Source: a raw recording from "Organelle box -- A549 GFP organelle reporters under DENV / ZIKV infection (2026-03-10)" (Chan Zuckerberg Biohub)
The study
Live A549 human lung adenocarcinoma cells, each well carrying one GFP-tagged organelle marker, were imaged in 3D every 6 h on a spinning-disk confocal in two uninfected wells, a Dengue-virus well and a Zika-virus well. The collection allows organelles and cell shape to be compared with and without infection.

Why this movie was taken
It is one of 31 uninfected control fields for the chromatin marker (wells A2 and B2), a baseline for the Dengue (C2) and Zika (D2) fields. It was not chosen for any event and may be uneventful. Left: GFP-tagged H2BC21, marking chromatin, as the archive's maximum projection, which may not span the cells' whole depth; gamma 0.7, fixed contrast, brightest parts can saturate. Right: label-free phase reconstructed from brightfield, one plane of the same field. 0.353 µm per pixel. Four frames, at 0, 6, 12 and 18 h after the first. No virus was added to this well. Cells can move, divide or detach unseen between frames. Bleaching, drift and focus are uncorrected, so brightness or sharpness changes need not be biological. Fields of one well may overlap.

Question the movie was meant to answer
Without virus, what do the number, position, shape and chromatin appearance of nuclei, and the cells in phase, look like over 18 h, and what, if anything, changes?

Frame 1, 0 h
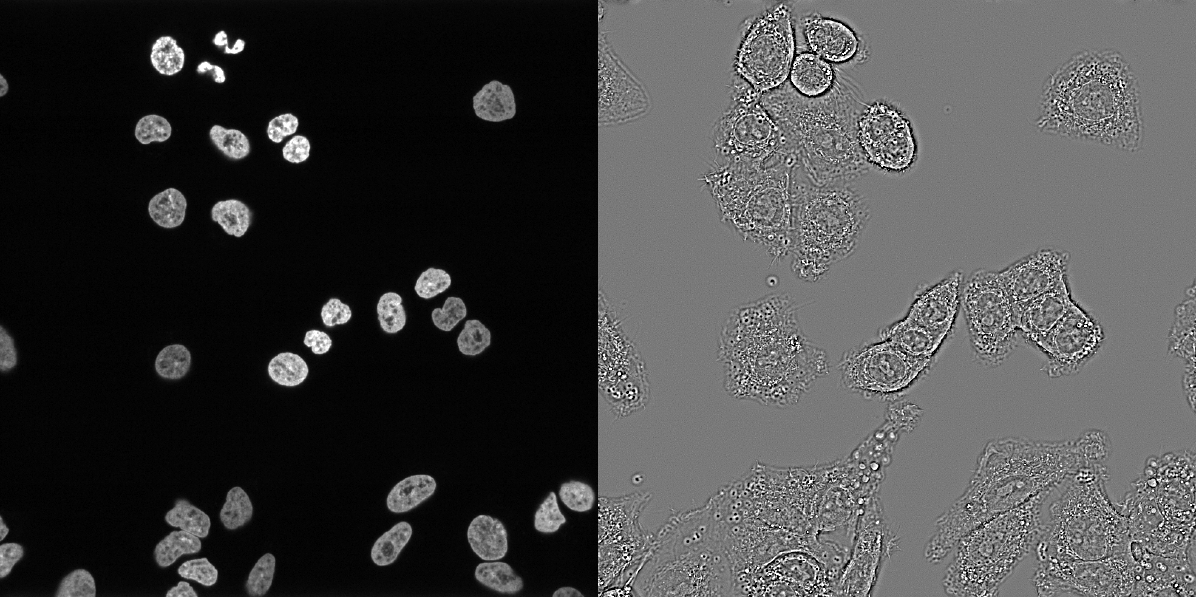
These are A549 lung adenocarcinoma cells, an epithelial line that grows as an attached sheet and, in other work, doubles about once a day (23.6 h in one study, PMC7781920). H2BC21 is a core histone packed into nucleosomes, so its GFP tag reports where chromatin lies and how compact it is. Nucleoli, poor in chromatin, appear as dark holes. Dengue and Zika viruses copy their RNA in the cytoplasm, but some of their proteins enter the nucleus: in liver cells Dengue capsid binds core histones, H2B included (PMC3164731), and Zika NS5 forms nuclear shells (PMC6953166). Infection could therefore act on chromatin directly as well as indirectly; this uninfected well shows what ordinary growth and division do over 18 h.

The culture is subconfluent and proliferating. Most cells are in interphase, flat and well spread in phase, with smooth oval or indented nuclei and mottled chromatin. Near the top, two neighbouring rounded cells each hold a small, curved, intensely bright chromatin mass, as expected of sisters in telophase whose chromatin is still condensed. Just below, a rounded cell body holds two small, bright, closely paired nuclei with textured chromatin, probably daughters slightly further into decondensation, although a binucleate cell is possible. Another small bright pair in the central chain may also be recent sisters. Larger, dimmer nuclei in spread cells fit more dispersed chromatin, but reporter expression probably also varies between cells.

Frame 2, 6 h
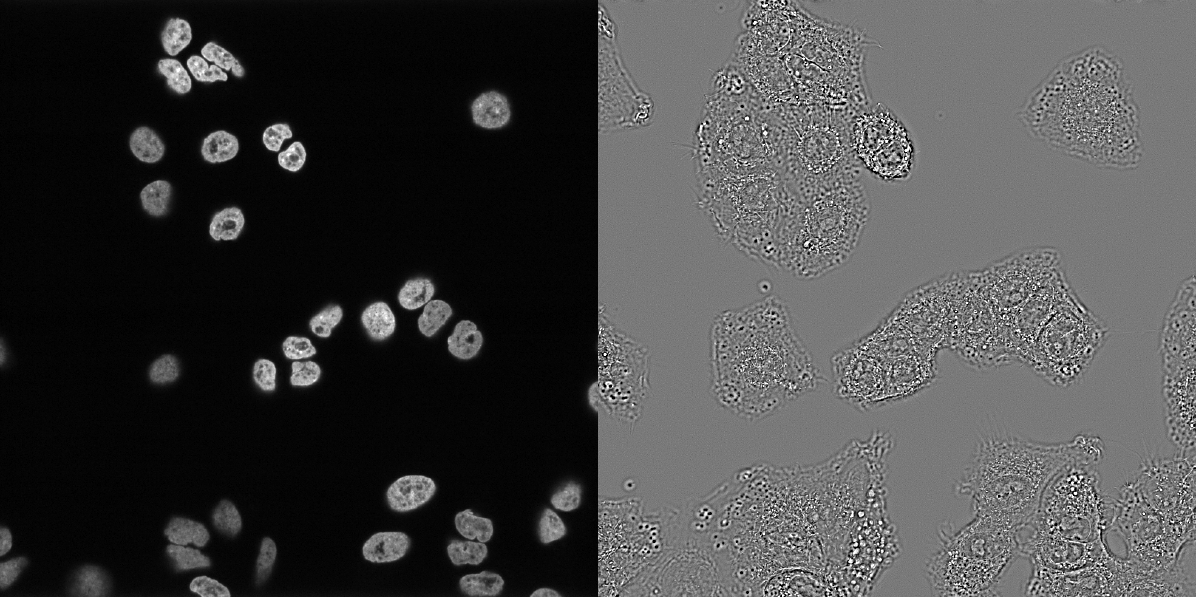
The cells are cycling: mitoses under way at 0 h have finished and others began and ended unseen. At the top, three chromatin masses have become four interphase nuclei, and the rounded cells have flattened back into the sheet. The telophase sisters have decondensed into elongated, lobed nuclei; the coarse-textured nucleus beside them, in a cell already rounding at 0 h, probably divided. In the central chain, the large lower nucleus is replaced by two smaller ones, and a similar replacement at lower right suggests a third division. Large nuclei giving way to small pairs fits replicated G2 genomes being split.

The small sister pair in the chain has enlarged, with smoother chromatin and clearer nucleoli, as expected when nucleoli re-form in G1. The close pair below the top cluster has decondensed similarly, yet still shares one compact, rounded body, making a binucleate cell more likely than I first judged. Chain cells now form a more continuous sheet. Several blurred, dimmer nuclei probably reflect focus.

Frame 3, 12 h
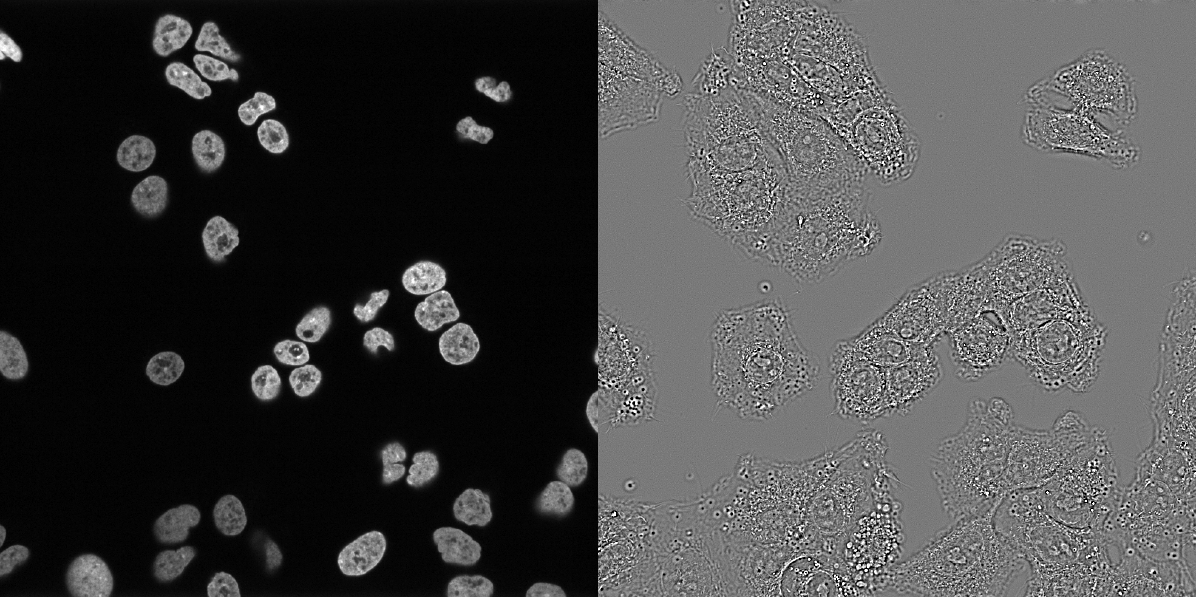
At least three more cells have divided since 6 h, so proliferation continues without virus. The isolated cell at upper right has become two daughters joined by a narrow waist between deep clefts, its nucleus of about 162 µm² replaced by two of about 91. Single nuclei in the central chain and in the lower group have likewise been replaced by close pairs. These sister nuclei are small, bent or deeply notched, with decondensed chromatin, which fits early G1. Their irregular outlines probably arise as the envelope re-forms around an uneven chromosome mass, before nuclear growth smooths them.

Sisters from the previous interval support that course: at the left end of the chain their nuclei have grown from about 89 to 108 µm², and at lower right from about 115 to 160, and most are rounder. Growth probably reflects nuclear import and chromatin decompaction, perhaps also S-phase replication.

The close pair below the top cluster now lies slightly farther apart, and its compact body has flattened. This weakens my binucleate reading; slowly spreading sisters are again plausible, although a border between them is uncertain.

One lower-centre cell is packed with refractile vesicles up to roughly 2 µm across, crowded around a dim, dented nucleus. The cluster is denser than at 6 h, so this cell is accumulating lipid droplets, lamellar bodies or vacuoles, which phase cannot tell apart.

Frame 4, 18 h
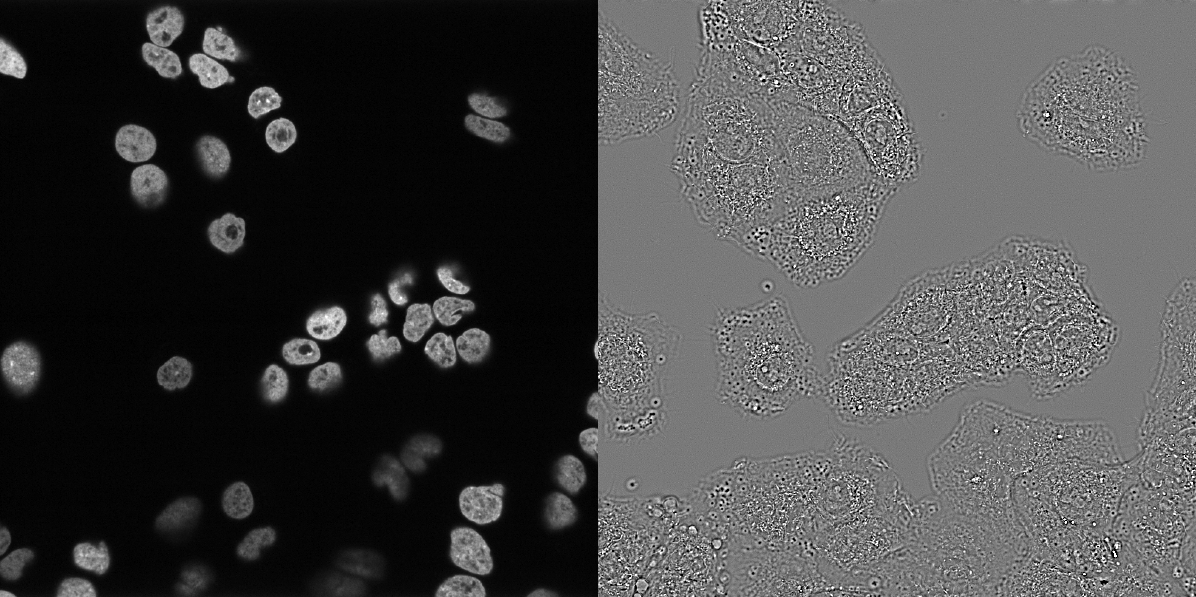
Proliferation continues without virus, most clearly at the right end of the central chain, where three large nuclei at 12 h (about 155 to 175 µm² each) have become six smaller ones. The likeliest explanation is that all three cells divided. The new nuclei are crescent-shaped, notched or flattened against neighbours, and their chromatin is already decondensed, so they fit early G1. At lower left, a large nucleus replaced by a smaller pair is probably a fourth division. At lower centre, the single nucleus that was largest in the field at 12 h has given way to two blurred nuclei side by side, a probable fifth.

The daughters of the 12 h chain division remain lobed, so nuclear rounding can take more than 6 h, perhaps because crowding deforms them. At upper right, the cleft has closed and two smooth nuclei lie side by side within one spread outline. The daughters may have re-adhered, but failed cytokinesis is possible, making my "two daughters" less certain. The other doubtful pair, below the top cluster, now shows a line in phase between its nuclei, probably a cell border, which favours two sister cells.

The dense vesicle cluster at lower centre has gone, and flat, ordinary cytoplasm lies there. The cell may have dispersed its vesicles, moved or detached; nuclei there cannot be matched one to one, so a single loss cannot be excluded, though no fragmented nucleus shows death. Several lower nuclei are dim and blurred beside sharp neighbours, probably because they lie at another height.

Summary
A549 cells grow as an attached epithelial sheet. Each cycle, chromatin condenses, separates and decondenses in two smaller G1 nuclei that then enlarge. The H2BC21 reporter shows all but the condensation at entry. At 0 h, one sister pair near the top was in telophase; by 6 h their chromatin was decondensed, the nuclei lobed and the rounded cells flattened. Three further probable nuclear divisions fell between 0 and 6 h, three between 6 and 12 h, and about five between 12 and 18 h, inferred from single nuclei replaced by small pairs.

In the central chain, nuclei rose from 7 to 8, 9 and 12, while gaps between cells closed. The chain's first division was at its left end; the later four were at its right, in cells all present at 0 h, so no cell need have divided twice.

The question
The movie answers it partly. Without virus, visible nuclei rose from about 36 to 38, 43 and 49, counting those cut by the edges, where some entered or left; cells came to cover roughly two-thirds of the field, from about half. Interphase nuclei stayed mostly oval, with mottled chromatin and dark nucleoli; recently divided ones were small, bent or notched, then usually enlarged and rounded. The top cluster gained one nucleus by 6 h and then held at ten, while its cells spread together. Comparing 0 with 6 h, and 12 with 18 h, shows this best. Small, lobed or paired nuclei also appear in two other uninfected fields, one from each well, so they are normal here and should not alone be scored as viral effects. Six-hour gaps leave mitotic timing and some lineages unresolved, and dim lower nuclei at 18 h prevent intensity comparisons.

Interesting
1. The four cells at the chain's right end became eight between 6 and 18 h, one dividing by 12 h and three afterwards. They may be a clone with inherited cycle timing, or neighbours responding to a shared local environment. Two of the four had dimmer reporter at 0 h, which argues weakly against one recent clone. I am fairly confident of the count, unsure of the cause. Imaging every 10 minutes with a FUCCI cycle reporter, starting from single cells, would separate these.

2. The isolated upper-right cell had one nucleus at 6 h, two nuclei in nearly separate lobes at 12 h, and two adjacent nuclei within one outline at 18 h. This could be furrow regression producing a binucleate cell, or sisters re-adhering. Confidence is moderate to low; a membrane marker and midbody staining would decide.

3. A lower-centre cell gathered large vesicles, few and scattered at 0 h, clustered by 6 h, densest at 12 h and gone at 18 h. They could be lipid droplets, lamellar bodies, vacuoles or stress blebs; in other work A549 cells hold lipid bodies and, after weeks in culture, multilamellar bodies (PMC5085087). A similar cluster is present at 0, 12 and 18 h in another uninfected field, so vesicles alone need not mean infection or dying. Whether this cell cleared them, moved or detached is unresolved. Confidence in their identity is low; neutral-lipid and LysoTracker dyes with a caspase reporter would test this.

